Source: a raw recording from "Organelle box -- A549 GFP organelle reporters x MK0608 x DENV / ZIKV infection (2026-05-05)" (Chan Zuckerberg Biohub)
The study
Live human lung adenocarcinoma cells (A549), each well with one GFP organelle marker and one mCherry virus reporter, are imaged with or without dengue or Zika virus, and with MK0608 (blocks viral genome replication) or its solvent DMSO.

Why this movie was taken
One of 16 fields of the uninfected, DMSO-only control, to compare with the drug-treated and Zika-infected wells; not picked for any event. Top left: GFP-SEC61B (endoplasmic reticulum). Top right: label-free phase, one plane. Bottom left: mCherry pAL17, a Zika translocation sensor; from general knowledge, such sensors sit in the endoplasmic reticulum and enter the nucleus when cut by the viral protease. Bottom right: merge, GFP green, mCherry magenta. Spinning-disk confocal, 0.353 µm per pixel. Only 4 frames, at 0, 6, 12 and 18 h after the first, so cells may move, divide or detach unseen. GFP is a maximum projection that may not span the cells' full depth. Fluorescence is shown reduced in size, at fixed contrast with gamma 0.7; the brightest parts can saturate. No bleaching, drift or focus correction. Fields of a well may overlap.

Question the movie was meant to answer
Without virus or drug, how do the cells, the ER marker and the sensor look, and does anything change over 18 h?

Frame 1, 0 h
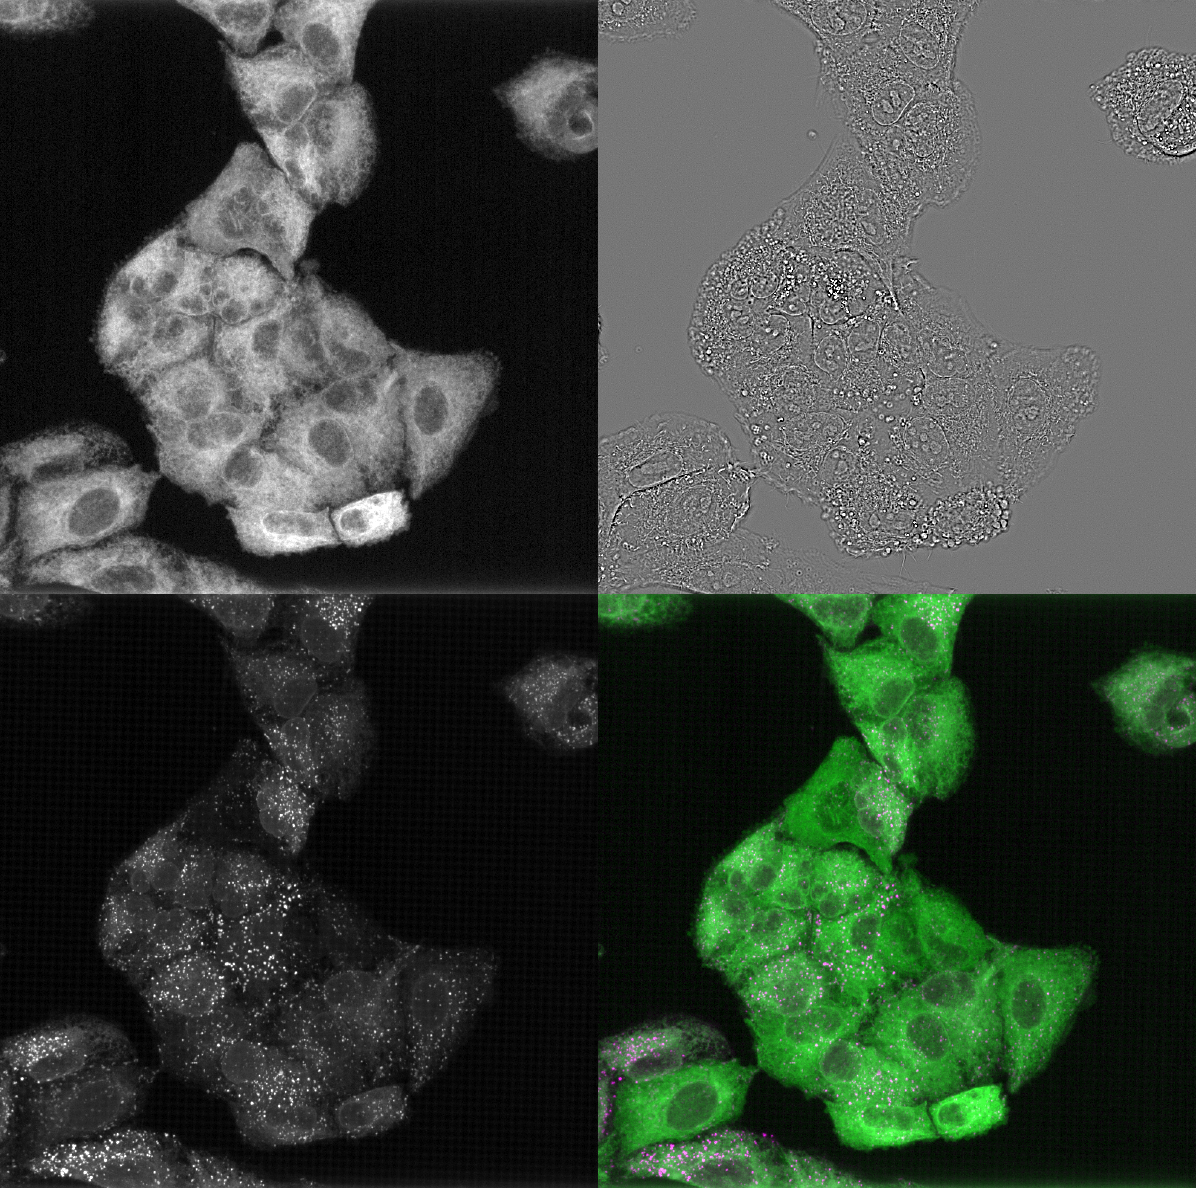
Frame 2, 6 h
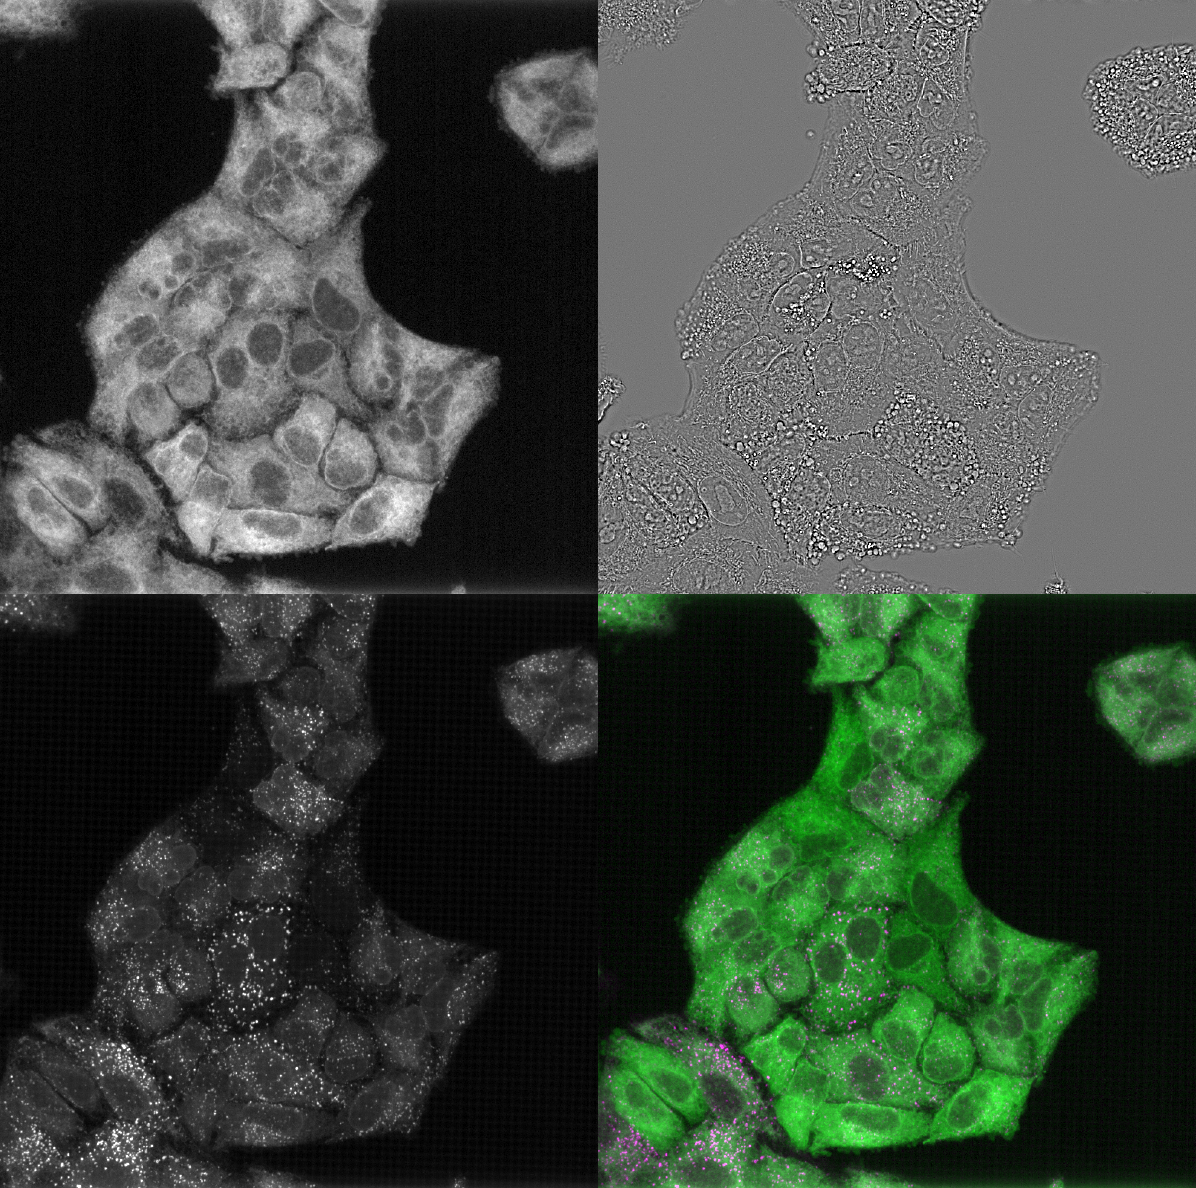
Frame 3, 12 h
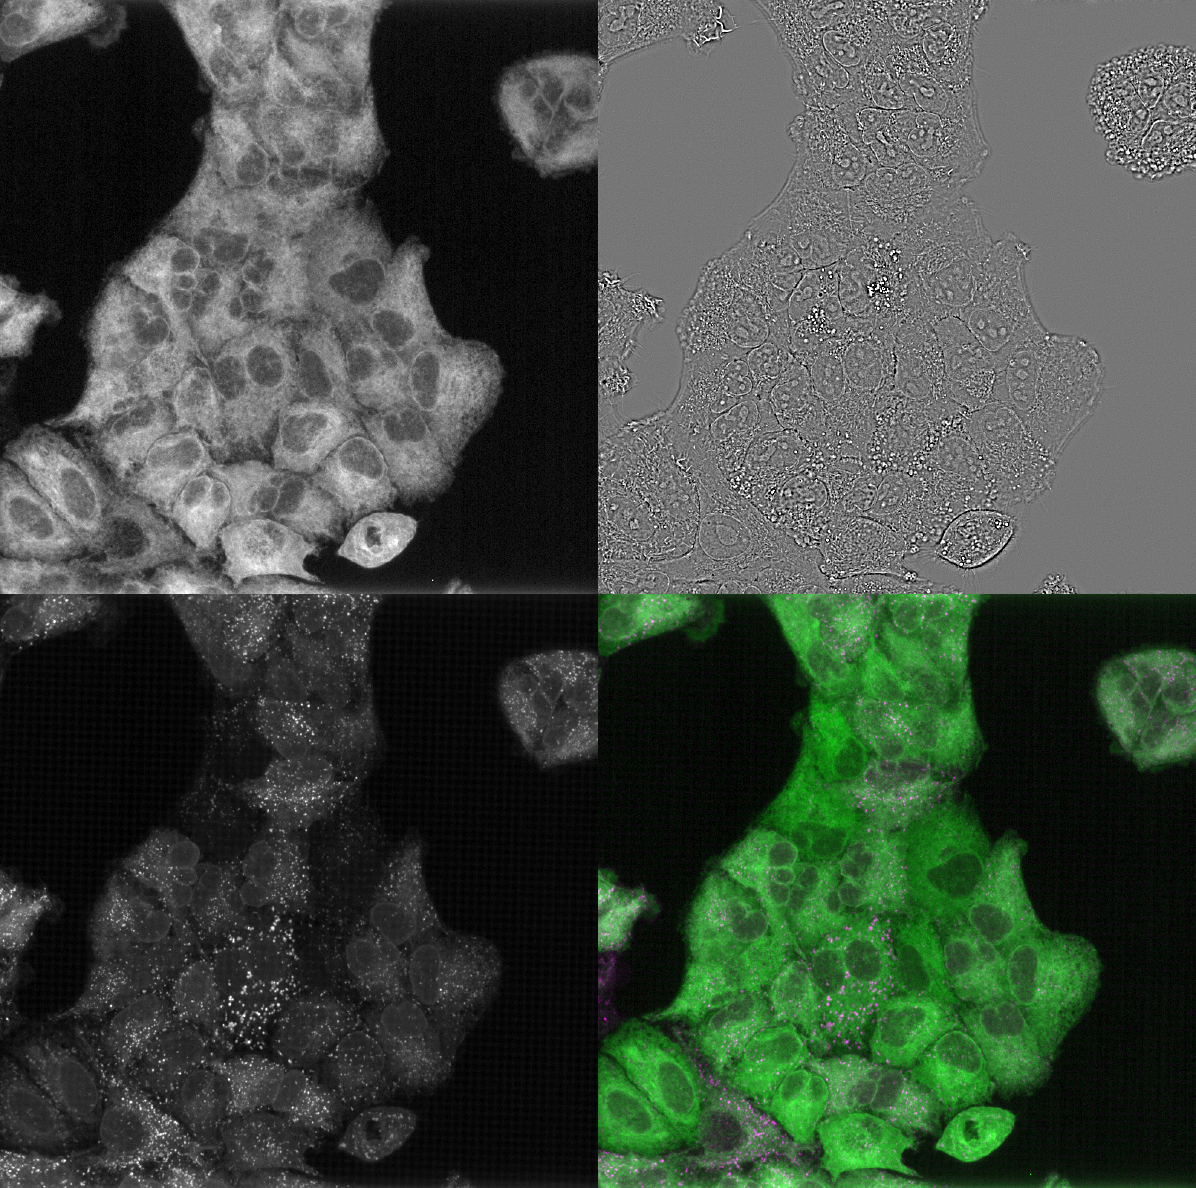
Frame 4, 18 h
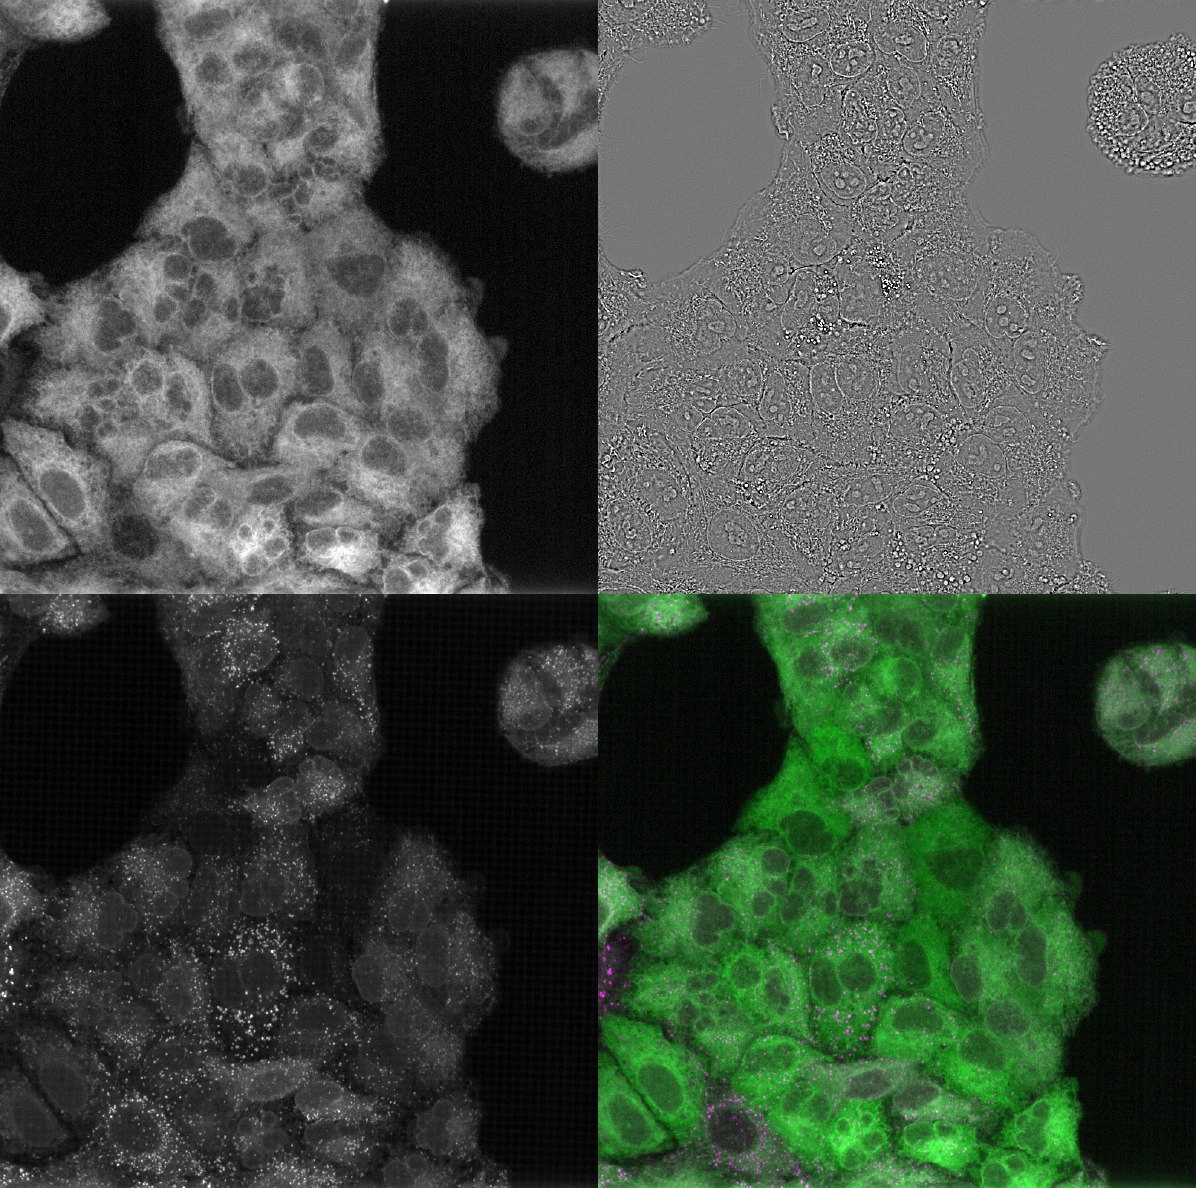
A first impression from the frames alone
Many untreated cells have nuclei split into clusters of SEC61B-rimmed compartments, most conspicuous at 18 h. Seen: one waist cell at 0 h has bright lines dividing its nuclear area. Later frames show several cells with tight groups of small dim compartments, each outlined by SEC61B, and at 18 h they are prominent in several separate regions. Faint sensor rims and phase nucleoli in some make lobed, multiple or micronucleated nuclei more likely than vacuoles. Established: missegregated chromosomes can acquire separate envelopes after mitosis, and envelope remodelling can also lobe an interphase nucleus. Inference: the reporter line may carry a segregation or envelope defect, perhaps worsened by imaging or by overexpressing two ER membrane proteins. This matters for the study because a nuclear-entry sensor is harder to score in fragmented nuclei, and micronuclei may leak. Whether the fraction truly rises is untested, since flattening could make lobes easier to see.

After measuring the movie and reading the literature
Untreated reporter cells sometimes have multi-part nuclei
In these lung cancer reporter cells, without virus or drug, some cells have a nucleus divided into deep lobes or several membrane-rimmed pieces; it is already there in the first frame, it is not shown to increase over 18 hours, and its cause is untested.

What is missing comes first. There is no DNA or lamin label, no z-stack, and no parental, unimaged or single-reporter line. So neither DNA content nor cause can be tested here, and the claimed rise with time is not shown.

What is seen: some untreated A549 reporter cells have a nucleus split into SEC61B-rimmed parts. Of 12 of the most fragmented-looking cells at 18 h, 8 also have several outlines in the sensor channel, about three of them as separate bodies and the rest as joined lobes or pairs. Four have a single outline. The GFP is a maximum projection, so ER folded over or under one nucleus can produce false divisions, and for those four it probably did. At 0 h, three of six picked cells are supported, all on the left flank. The waist cell that the reader cited is not: its bright lines lie over granular cytoplasm beside the nucleus.

The compartments resemble nuclei. Inside-to-cytoplasm ratios were 0.59 for GFP and 0.84 for sensor, against 0.61 and 0.84 in ordinary nuclei; three cell gaps were darker in both. Only three gaps were usable, and one compartment had a gap-like sensor value. Several contain nucleolus-like bodies.

In shuffled tiles from five uninfected fields, scored on GFP by one reader, at least three compartments occurred in 4/79 cell profiles at 0 h and 8/83 at 18 h (p=0.37). Any lobed, septate or multi-part nucleus occurred in 24/79 and 34/83 (p=0.19). These figures are inflated by projection, and power is low. By eye, similar nuclei occur in all five other movies; in scored tiles, strong clusters appeared in two of the four uninfected ones.

The plainest explanation is nuclear lobing plus occasional multi-micronucleation in an aneuploid cancer line. This is inference. Of two mitotic-looking cells checked 6 h later, one site held multi-part cells and the other a near-normal nucleus. A defect caused by the reporters remains possible for the whole line, but in one field 11 multi-part and 20 single-nucleus cells did not differ in reporter level (p at least 0.36). In RPE-1, GFP-Sec61beta alone left mitotic fates like the parental line (PMC9066052). Light is a weak rival, since the feature is there in frame 1.

The nearest paper opened, PMC9066052, already shows Sec61beta imaging of ER-wrapped chromosomes and micronuclei; PMC8371933 describes micronuclei clusters in cancer cells. What is left as new is only their occurrence in this line. The use is a caution: score a nuclear-entry sensor with multi-part nuclei in mind, and check the archive's 3D data.

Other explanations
1. The reporters or clonal selection cause a segregation or envelope defect: about 20%. Its needed test, parental and single-reporter lines, cannot be run. A dose test came out against it: in main frame 4, 11 multi-part and 20 single-nucleus cells had similar local GFP (median 0.315 vs 0.327, p=0.47), diffuse sensor (0.075 vs 0.069, p=0.38) and sensor puncta level (0.187 vs 0.145, p=0.36); small, unblinded, with neighbouring cells in each disc, and one field, so it cannot exclude a defect shared by the whole line. In RPE-1, GFP-Sec61beta control and parental cells had similar mitotic fates (PMC9066052).
2. Imaging light as main cause: under 10%. Present in frame 1; no significant rise, though any-class moved 30% to 41%. Unimaged cells needed; not available.
3. Vacuoles or cell gaps: under 5% for cells with sensor outlines and nucleoli; it may hold for single compartments such as x345,y535. The waist cell's lined area is probably organelle-rich cytoplasm.
4. ER folds projected over one nucleus: sufficient for the 4/12 single-outline cells; not for the 8/12. A z-stack is needed; not available.
Rivals can overlap.

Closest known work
Nearest: PMC9066052 (opened). Same: live GFP-Sec61beta imaging, ER membranes and micronuclei, spontaneous ensheathed chromosomes in HeLa. Differs: RPE-1, HCT116, DLD-1 and HeLa, mostly induced, DNA labelled. Left as new: only that this unpublished A549 reporter line shows such nuclei without treatment.
PMC8371933 (opened): 'micronuclei clusters' of variable size from one cell, most common in cancer samples, especially after drugs; a review-type account, no A549 reporter line in the passages read.
PMC9640912 (opened): ER-anchored flavivirus protease sensor with nuclear localization signal in U2OS; passages read do not mention micronuclei.
PMC10620154 (opened): strong light prolongs mitosis in RPE1.
PMC11335204, PMC7502055 (abstracts only): multi-micronucleation with spindle faults; persistence of micronuclei.
PMC9377710 (abstract only): bilobed nuclei, F-actin and lamin A.

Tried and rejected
Automatic dark-compartment segmentation: outlined cell gaps and missed visible small compartments; counts not used. Its raw sensor in/out medians (0.60-0.79 for small regions) are below the hand-placed 0.84 and mix gaps with compartments. Two misplaced gap points discarded. Mitosis tracing: 2 cells, one each way; three further intended mitosis crops in that call did not give a usable before-and-after pair. A549 baseline rate: no usable number found. Zika field E4_3 was viewed but not counted, as infection changes the ER strongly at 18 h.

